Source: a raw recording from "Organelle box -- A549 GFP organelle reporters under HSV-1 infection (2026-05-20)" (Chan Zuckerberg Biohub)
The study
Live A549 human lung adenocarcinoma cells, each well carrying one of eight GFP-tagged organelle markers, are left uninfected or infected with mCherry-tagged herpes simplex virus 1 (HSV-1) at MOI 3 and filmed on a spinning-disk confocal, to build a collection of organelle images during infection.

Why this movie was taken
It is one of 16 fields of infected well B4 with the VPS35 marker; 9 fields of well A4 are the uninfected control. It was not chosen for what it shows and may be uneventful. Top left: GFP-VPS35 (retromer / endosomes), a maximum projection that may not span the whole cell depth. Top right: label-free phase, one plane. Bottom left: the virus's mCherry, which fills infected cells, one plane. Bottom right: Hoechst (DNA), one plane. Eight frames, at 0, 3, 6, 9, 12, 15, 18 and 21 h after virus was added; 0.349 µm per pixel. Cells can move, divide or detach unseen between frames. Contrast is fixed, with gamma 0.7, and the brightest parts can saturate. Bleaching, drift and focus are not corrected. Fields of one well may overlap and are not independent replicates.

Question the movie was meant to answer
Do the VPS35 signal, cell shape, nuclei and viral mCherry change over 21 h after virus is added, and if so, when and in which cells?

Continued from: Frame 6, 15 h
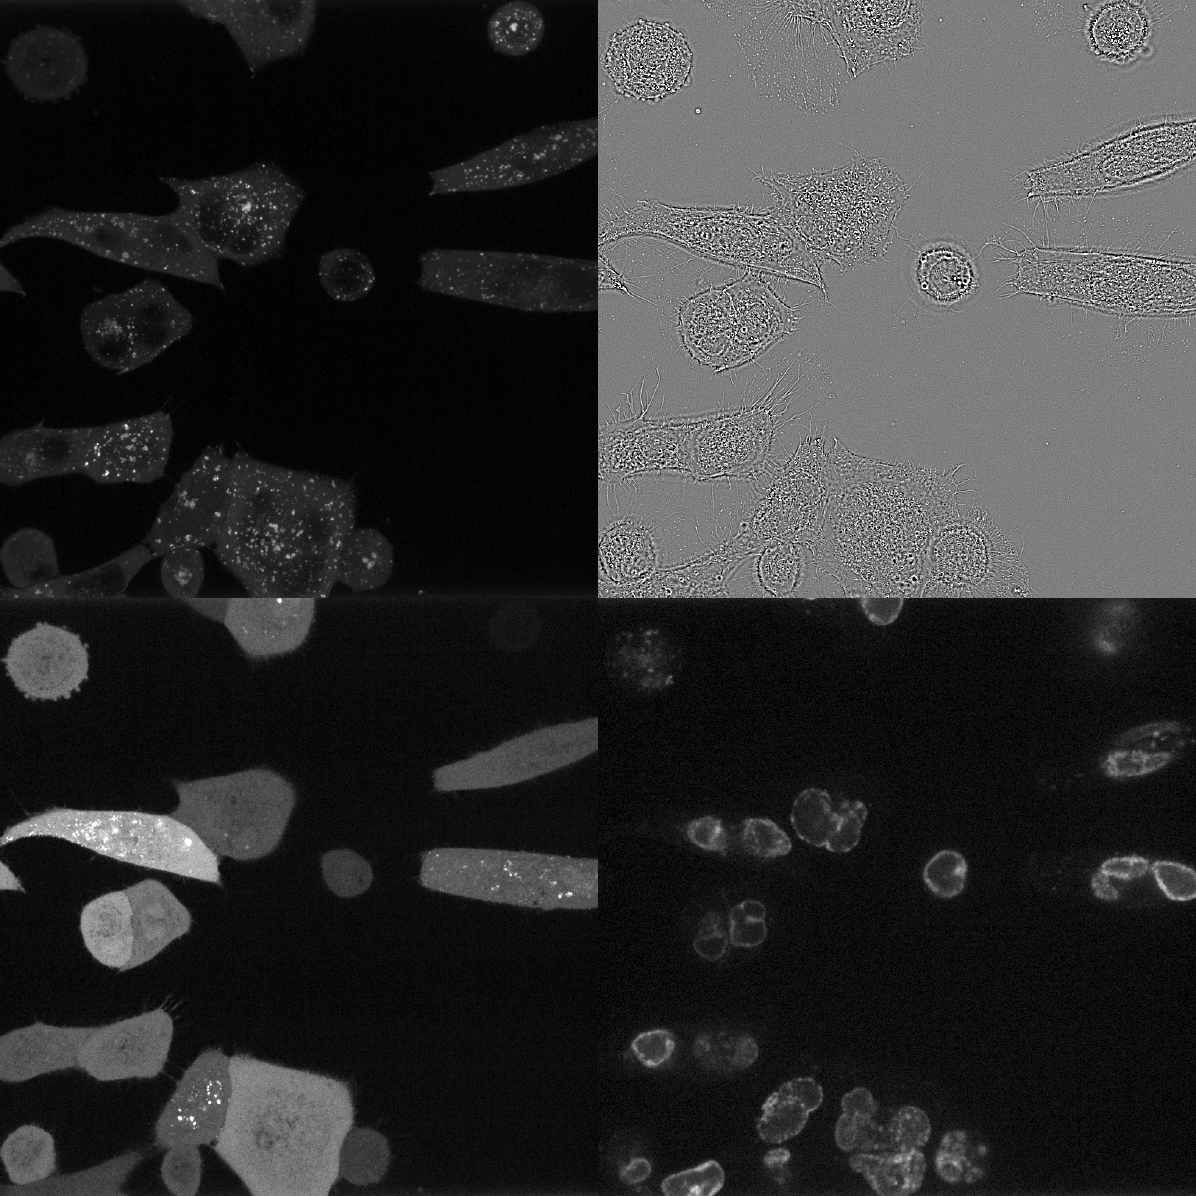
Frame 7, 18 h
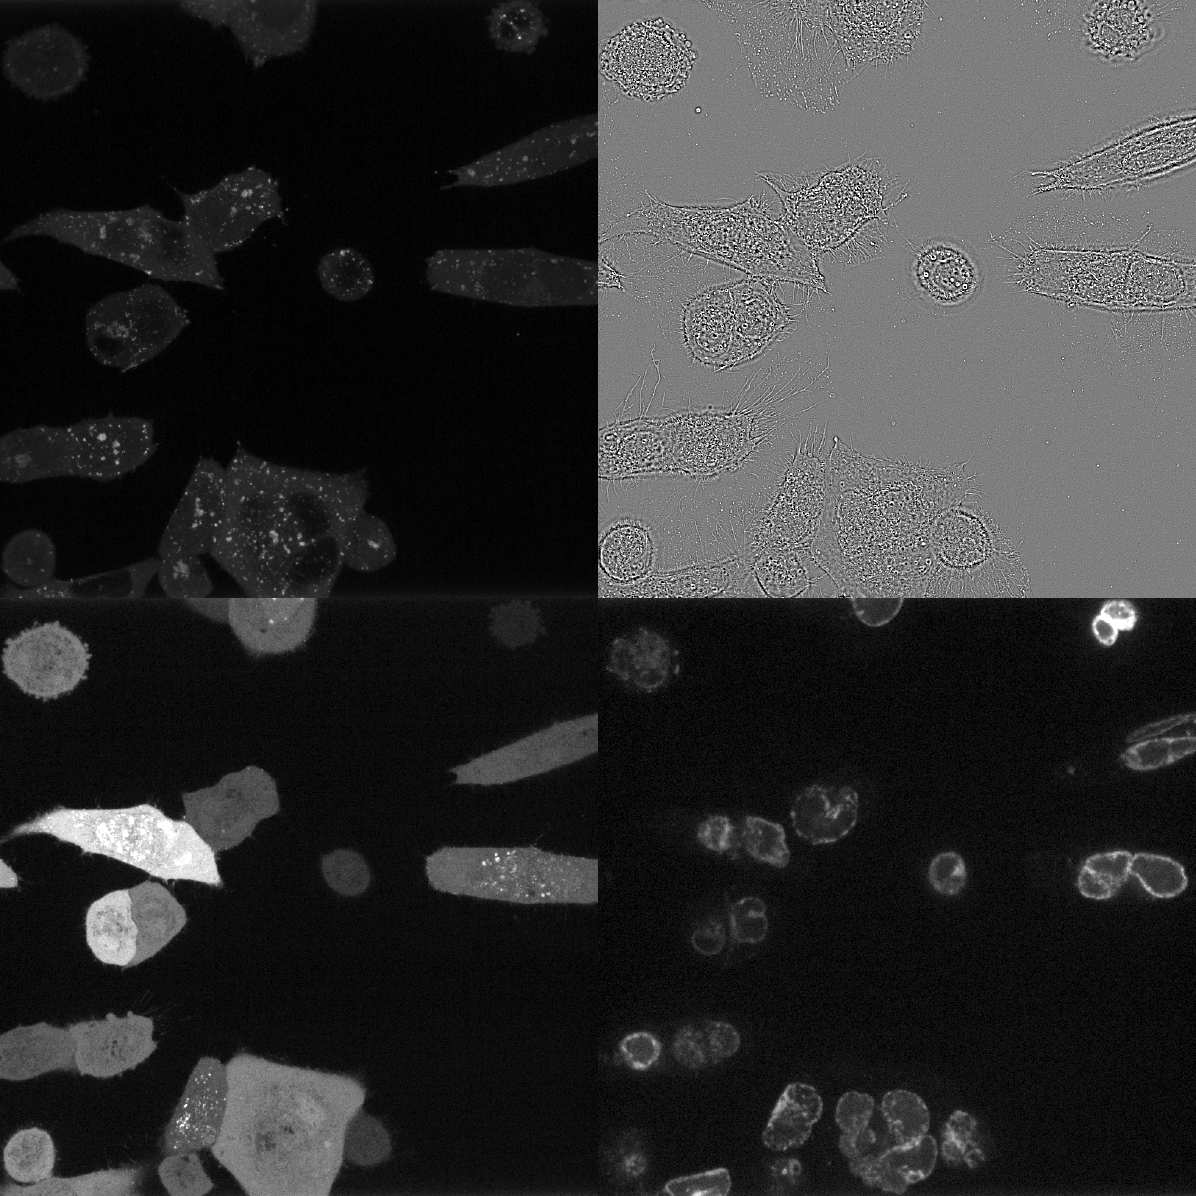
Viral expression is diverging between cells: mCherry has climbed to near saturation in the central spindle and risen further in the brighter half of the rounded pair, while many other cells have changed little. The dim cell touching the spindle has pulled in by about a third, from roughly 1,000 to 650 µm², leaving retraction fibres on its free side; it stays dim, so intact membranes probably still separate it from the spindle. The right-hand spindle's mCherry puncta are now more concentrated near its nuclei, fitting lysosomal or autophagic accumulation.

Retromer endosomes now look fewer and coarser in several cells. The contracted cell has lost many fine VPS35 puncta, and the VPS35-rich polygonal cell keeps fewer, rounder, larger bodies, suggesting endosome swelling or fusion; bleaching or focus could also hide small puncta. That polygonal cell has developed surface blebs, and its boundary with its neighbour is clearer, further weakening full fusion.

Several nuclei are smoother rings, including the right-hand spindle's, consistent with continued chromatin displacement. The shrunken cell at the top shows bright DNA again, so its dim blur at 15 h was probably defocus; that DNA now forms two hollow-looking bodies and its mCherry has more than doubled, so this cell is expressing viral genes late and has not simply died.

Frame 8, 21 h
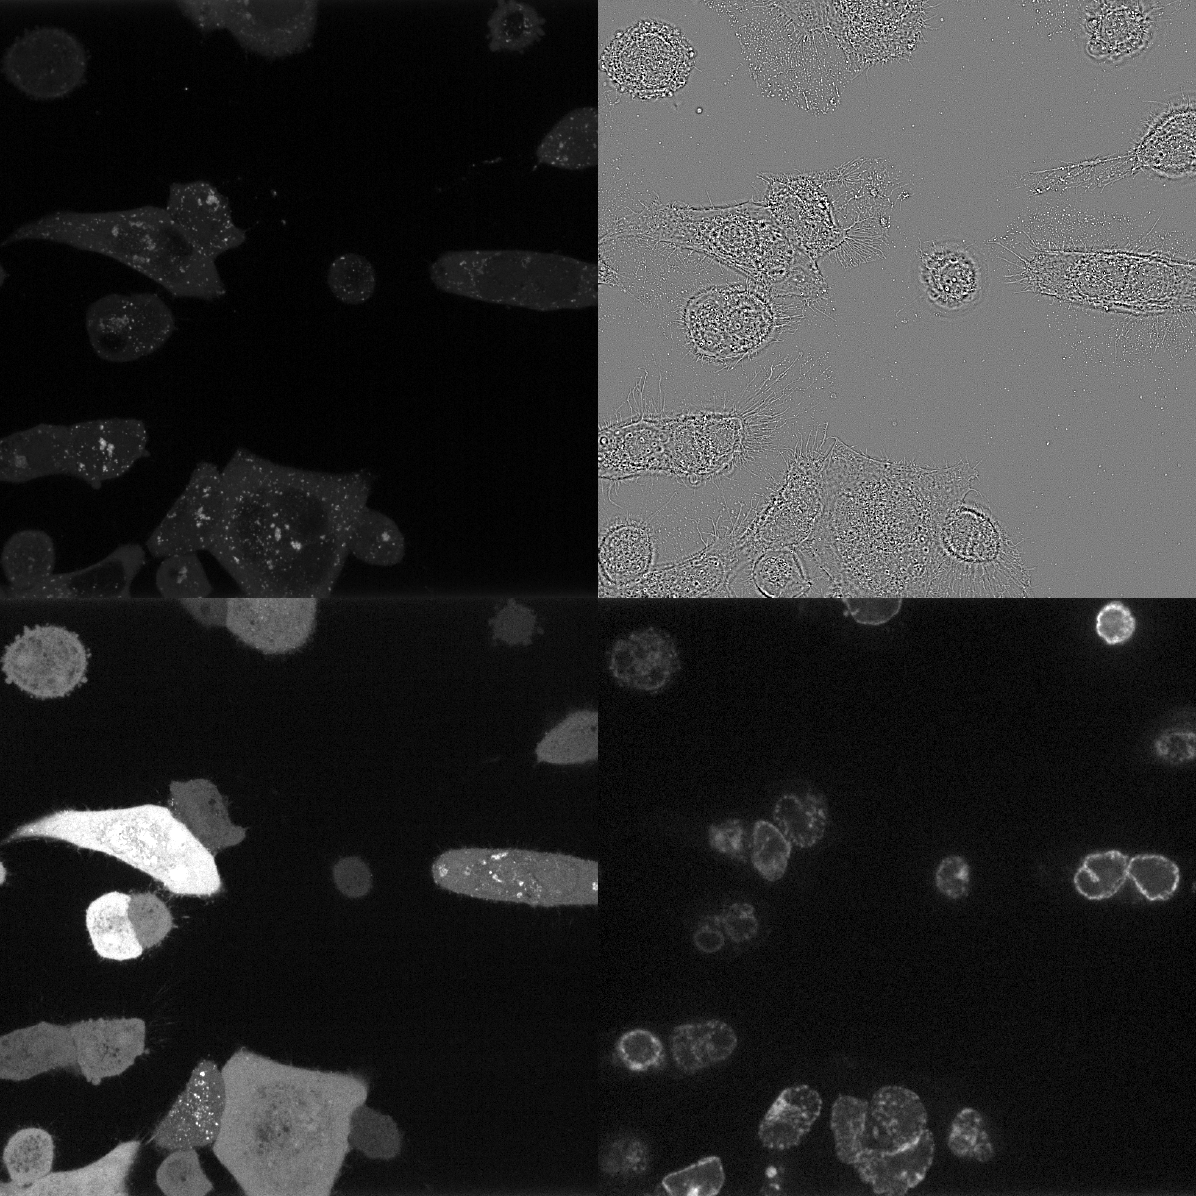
Late infection is now costing cells their adhesion, unevenly. The elongated cell has pulled its body back into a rounded mass, leaving a long tail with traces of VPS35. The dim cell touching the central spindle has contracted further, from about 650 to 420 µm², leaving retraction fibres and scattered VPS35-positive remnants where it was attached. Adhesion loss with cytoskeletal collapse is likely, though the right-hand spindle and large sheet remain spread.

Viral expression still diverges: much of the central spindle is saturated, which may hide its mCherry puncta, and the bright half of the rounded pair has risen to about twice its partner. Both keep sharp steps against dimmer neighbours, so contact has not led to fusion there. The small blebbing cell at the top is still gaining mCherry, so it remains synthetically active.

VPS35 is increasingly concentrated in coarse perinuclear clusters in the sheet and polygonal cell, consistent with endosome clustering or swelling. Its diffuse signal has fallen by almost half since 0 h against 20 to 30% in uninfected fields, so bleaching is probably only part of the loss. The polygonal cell keeps a few blebs but stays attached and bright, so blebbing has not led to prompt death. A small mCherry-positive cell beside the sheet still holds compact DNA bodies like those seen at 12 and 18 h, possibly nuclear fragmentation.

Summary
Retromer, marked by VPS35, sorts cargo out of endosomes, while HSV-1 remakes the nucleus for replication and later draws on cell membranes for its envelope. At 0 h, the spread, connected A549 cells carried many scattered VPS35 puncta and textured nuclei, with no mCherry. By 3 h, puncta had gathered beside the nucleus in several cells. By 6 h, the islands had broken up and cell cover had dropped from 53 to 33% of the field, although only three cells clearly showed faint viral mCherry. By 9 h, most cells expressed it, many nuclei were hollow, and some neighbours had probably fused. By 12 h, Hoechst mostly outlined smooth rings, consistent with replication compartments displacing chromatin. From 15 to 21 h, expression diverged: the central spindle reached saturation and one half of the rounded pair rose to twice its partner while other cells stayed dim. Over the same hours, VPS35 shifted toward fewer, coarser, often perinuclear bodies. By 21 h, some cells had contracted strongly, while others remained spread.

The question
Largely answered for this field. Viral mCherry clearly changes: absent at 0 and 3 h, clear in three cells at 6 h with traces in a few more, widespread by 9–12 h, then increasingly unequal to 21 h. Nuclei change in a few cells at 6 h and in most by 12 h; nuclei in uninfected fields stay textured. Shape changes broadly by 6 h, ahead of clear mCherry in most cells, with some respreading by 12 h and renewed contraction at 15–21 h. Three uninfected fields spread instead, reaching about 95% cover by 21 h, and two other infected fields retract early, so retraction probably follows infection; only one well of each kind was compared. VPS35 regroups at 3 h in two of three infected fields and no control. VPS35 puncta per cell area fall by more than half by 21 h in infected fields but by less than 20% in controls, and diffuse signal falls about 50% against 20–30%, so bleaching explains only part. Coarsening from about 15 h is clear here, most of all in the sheet and polygonal cell, and weaker or patchier in the other infected fields.

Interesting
Fusion appears selective. The central spindle and sheet probably formed by 9 h, yet the rounded pair kept a sharp mCherry step through 21 h. Surface glycoprotein levels or junction state might decide which contacts fuse. Confidence is moderate for fusion, low for cause; film every few minutes with a membrane dye, with and without glycoprotein-blocking antibody.

Reporter level and nuclear remodelling can part company. The droplet-filled cell had a dark nuclear area at 6 h and a ring by 12 h, but its mCherry levelled off at 12–15 h and stayed dim to 21 h. Replication may proceed with weak reporter expression, or rounding and stress may alter the nucleus. Confidence is low; stain ICP8 and label viral DNA in matched cells.

The cell that shrank and blebbed at the top before showing any mCherry first expressed it at 15 h and kept rising to 21 h. Collapse of shape can therefore precede detectable expression without stopping it. Confidence is high for the order, low for cause; pair a death dye with an immediate-early reporter.

mCherry puncta, faint at 9 h, persist from 12 to 21 h in the right-hand spindle and the cell beside the sheet, but not in every expressing cell, and rarely coincide with VPS35. They may be lysosomes or autophagosomes. Confidence is high for the puncta, low for identity; co-image LAMP1 and LC3, and compare bafilomycin-treated cells.

